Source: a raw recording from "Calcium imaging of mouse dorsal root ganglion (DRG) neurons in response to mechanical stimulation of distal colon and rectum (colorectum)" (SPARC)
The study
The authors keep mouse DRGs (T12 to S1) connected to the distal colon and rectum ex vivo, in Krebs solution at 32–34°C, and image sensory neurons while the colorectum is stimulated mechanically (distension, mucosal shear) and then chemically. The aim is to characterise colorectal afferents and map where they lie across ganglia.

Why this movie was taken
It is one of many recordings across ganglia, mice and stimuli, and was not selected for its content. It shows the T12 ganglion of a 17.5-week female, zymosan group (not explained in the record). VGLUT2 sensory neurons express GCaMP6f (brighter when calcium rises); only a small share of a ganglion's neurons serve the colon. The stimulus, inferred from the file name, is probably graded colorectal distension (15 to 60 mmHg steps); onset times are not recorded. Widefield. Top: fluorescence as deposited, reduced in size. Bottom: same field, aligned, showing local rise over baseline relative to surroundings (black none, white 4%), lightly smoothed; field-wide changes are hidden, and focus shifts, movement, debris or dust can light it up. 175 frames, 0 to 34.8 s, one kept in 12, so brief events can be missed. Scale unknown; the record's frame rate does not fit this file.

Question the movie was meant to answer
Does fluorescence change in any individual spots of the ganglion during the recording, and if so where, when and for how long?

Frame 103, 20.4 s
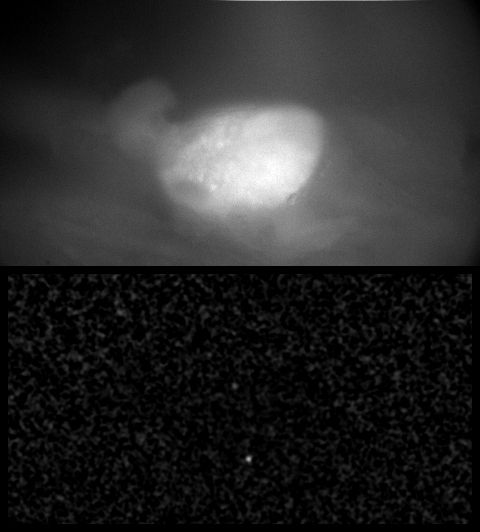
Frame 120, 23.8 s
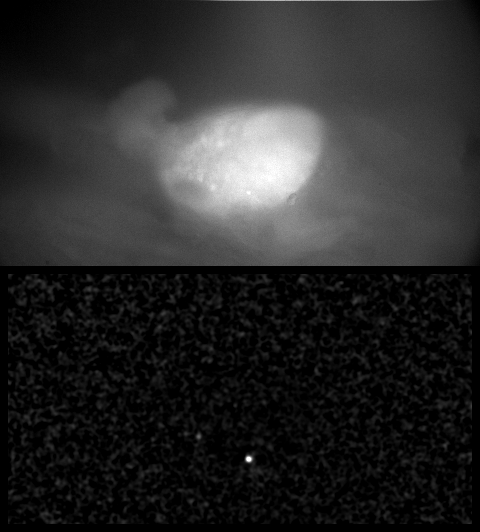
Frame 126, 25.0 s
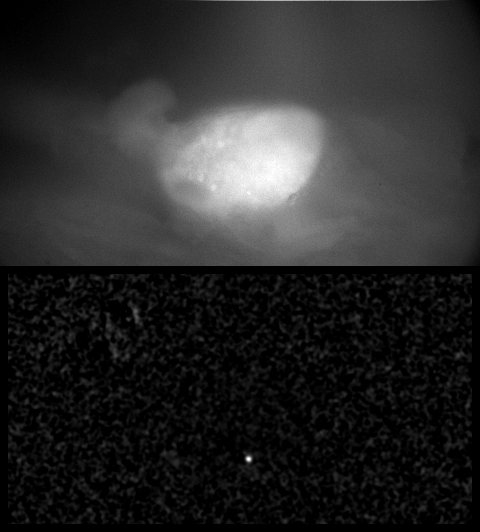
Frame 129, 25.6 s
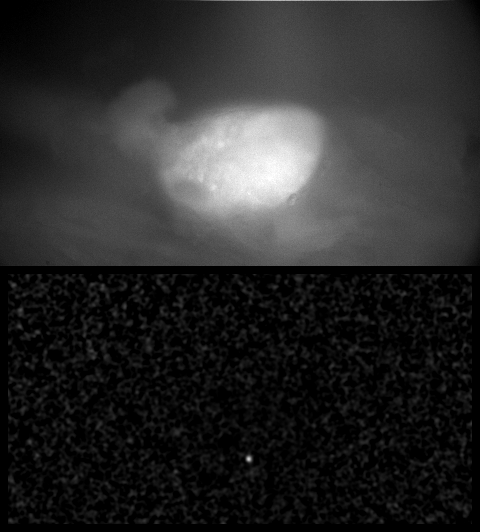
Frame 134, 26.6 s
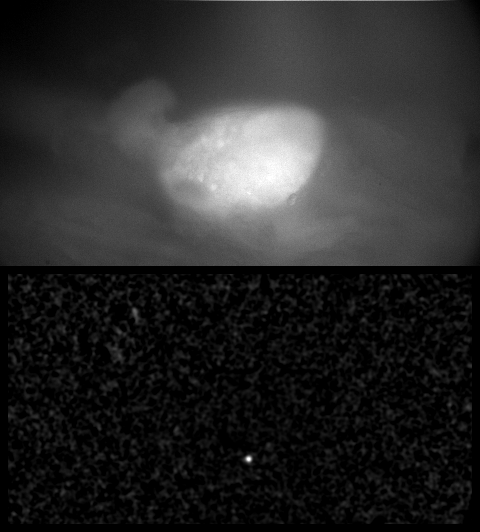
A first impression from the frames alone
A silent neuron switches on and stays loaded with calcium for at least 15 s, reversing its decline about three times. Seen: nothing at this spot before about 19.8 s. It then climbs to the display ceiling by about 21 s and dims to a low near 25.8-26.2 s. It rebounds by 26.6 s, dips near 30.4 s, jumps back by 31.0 s, peaks again near 32.8 s and is still high at the end. Its place does not move. Known: clearance alone cannot reverse a falling calcium signal, and GCaMP6f reports spike trains with a lag. Inference: a long train whose rate waxes and wanes on a scale of a few seconds. Possible causes are intrinsic bursting, an afterdischarge (the zymosan group makes sensitisation conceivable) or gut contractions driving the ending. The first rebound coincides with a slight tissue shift, so that rebound alone is weaker evidence.

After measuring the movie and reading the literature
Nerve cell lights up at third gut-stretch step
One sensory nerve cell in a mouse ganglion stayed dark for about 20 seconds, lit up at what looks like the third of four gut-stretching steps and stayed lit, with dips and rebounds, until the recording ended; this happened in one recording only and was absent in three others of the same ganglion.

What could not be tested comes first: there is no pressure record, the cell is silent in 0 of 3 possible repeats of the ganglion's imaging, that is, no repeat was found, and a simple step-driven model fails after the onset (R2 negative for four decay constants).

The observation itself is real, for one cell in one movie. A spot one cell wide, just inside the lower margin of this T12 ganglion, is flat to 0.5% until 19.8 s, climbs to 8% in about a second and is still at 8% when the file ends 15 s later. It falls to 3.6%, returns to 10.2%, falls to 4.4% and returns to 8.7%. These rebounds exceed anything at 249 other places (max about 1%), and 23 of 25 static spots hardly change. The spot does not move and the change is visible in the unprocessed panel, so neither the ratio display nor keeping one frame in 12 made it. It does share timing with tissue movement (R2 0.50 against a null 95% of 0.35).

That points to an ordinary explanation. In the S1 movie of the same mouse, tissue jerks mark four steps near 5 s, as the papers describe for 15, 30, 45 and 60 mmHg. Eight of the main movie's 12 strongest jerks fit that schedule 0.6 s later; four, including the strongest, do not. No random schedule of 1,000 fitted as well. The cell ignores inferred steps one and two, and rises at steps three and four (4.66 and 4.41 %/s against 0.14 and 0.63). A high-threshold colonic afferent would do this; the class is in the source paper and in a review.

I hold that at only about 45%. The first fall and the last rebound each come about 0.6 s before an inferred release, the signal halves inside step four, and it stays high for 3.6 s after the last release. The schedule was inferred after the trace was seen. Nothing exceeds 1.6% at the spot in Lyr2_4, a shear trial or another layer, though Lyr2_4's step timing was not confirmed (p 0.61) and its focus differs slightly. Three other active spots in the main movie do not start at the steps. A spontaneous burst train that coincided with the steps is about 33%; spontaneous DRG calcium activity in inflammation is in print.

The first reader is right that clearance alone cannot reverse a decline. Intrinsic bursting, afterdischarge and a zymosan effect remain untested. Nearest paper: PMC7991386, opened. What is left as new is one cell's unexplained waveform and tail.

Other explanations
1) Spontaneous or unrelated burst train coinciding with the steps, about 33%. For: 0 of 3 repeats; changes before releases; model fit fails after onset; another bright spot (198,170) was active at time zero before any inferred step and silent in the three other movies. Against: rises at both onsets three and four.
2) Colon contraction or changing wall tension driving the ending, about 14%. For: muscular afferents respond to contraction (PMC6288476); would explain changes within step four. Not testable without pressure.
3) Intrinsic bursting or zymosan-enhanced afterdischarge, about 5%. For: 7.95 ± 0.24% in the 3.6 s after inferred release, with a new rise to 9.6% at 32.8 s that is not decay. Against: one cell, no repeat, no matched group comparison; the tail is cut by the file end.
4) Focus or movement artefact, about 3%. For: R2 0.50, sharpness r 0.55. Against: 23 of 25 static spots nearly constant, 249-disc null and centroid.

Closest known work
NEAREST: PMC7991386 (opened): same rig, stepped distension, T12-S1 afferents, HT class, fused GCaMP6f responses. What is left as new: only the waveform of one cell (changes inside step four, activity past the last release, absence in the other trials).
PMC6513768 (opened): 791 lumbosacral colorectal afferents, same 5-s 15-60 mmHg steps; transients summate above 0.5 Hz, resolve to 4 Hz, beyond which intensity is a proxy for rate; usual return to baseline 1-2 s. Differs: lumbosacral; no sustained case in the passages read.
PMC6288476 (review, passages read): high-threshold splanchnic endings respond above about 40 mmHg, mesenteric ones often adapt rapidly, muscular ones respond to contraction. Differs: electrophysiology, no such waveform in the passages.
PMC11017743 (passages read): spontaneous calcium activity of L4 DRG neurons in inflammatory pain, GCaMP6s, in vivo. Supports the spontaneous rival; differs in organ and preparation.
PMC3791392 (passages read): stretch-evoked calcium transients in colonic spinal afferent endings with muscle paralysed. Differs: endings, not somata.
Seen in search only: PMC3995067, PMC4983623, PMC4220011.

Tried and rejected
Focus or shift as main cause: rejected, though the shared timing with movement is real. Simple leaky step model: fits the onset (R2 0.59-0.82 overall) but fails after 20.8 s (R2 -1.2 to -3.9). Lyr1_2 as a simultaneous second plane: rejected, frame-to-frame movement uncorrelated (0.00, 0.07). Same-schedule fit in other movies: Lyr2_4 p 0.61, Lyr1_2 p 0.054, S1 (source of the template) p 0.026, L2 0 of 1,000 at a 5.2 s earlier lag; so the steps are not confirmed in Lyr2_4. Other active spots in the main movie: first crossings at 14.6, 17.4 and 27.6 s for (300,131), (235,119), (207,200) do not sit at inferred step onsets, so step-locking is not general. Deconvolution: rate waxes and wanes for decays 0.7, 1.5 and 3 s, but 3 s gives negative rates. Automatic peak counts in S1 and L2 reflect movement. Lyr1_3_S not opened (limit). Tests that cannot be run here: pressure regression, full-rate trace, muscle block, single-fibre recording, zymosan versus saline on matched cells.

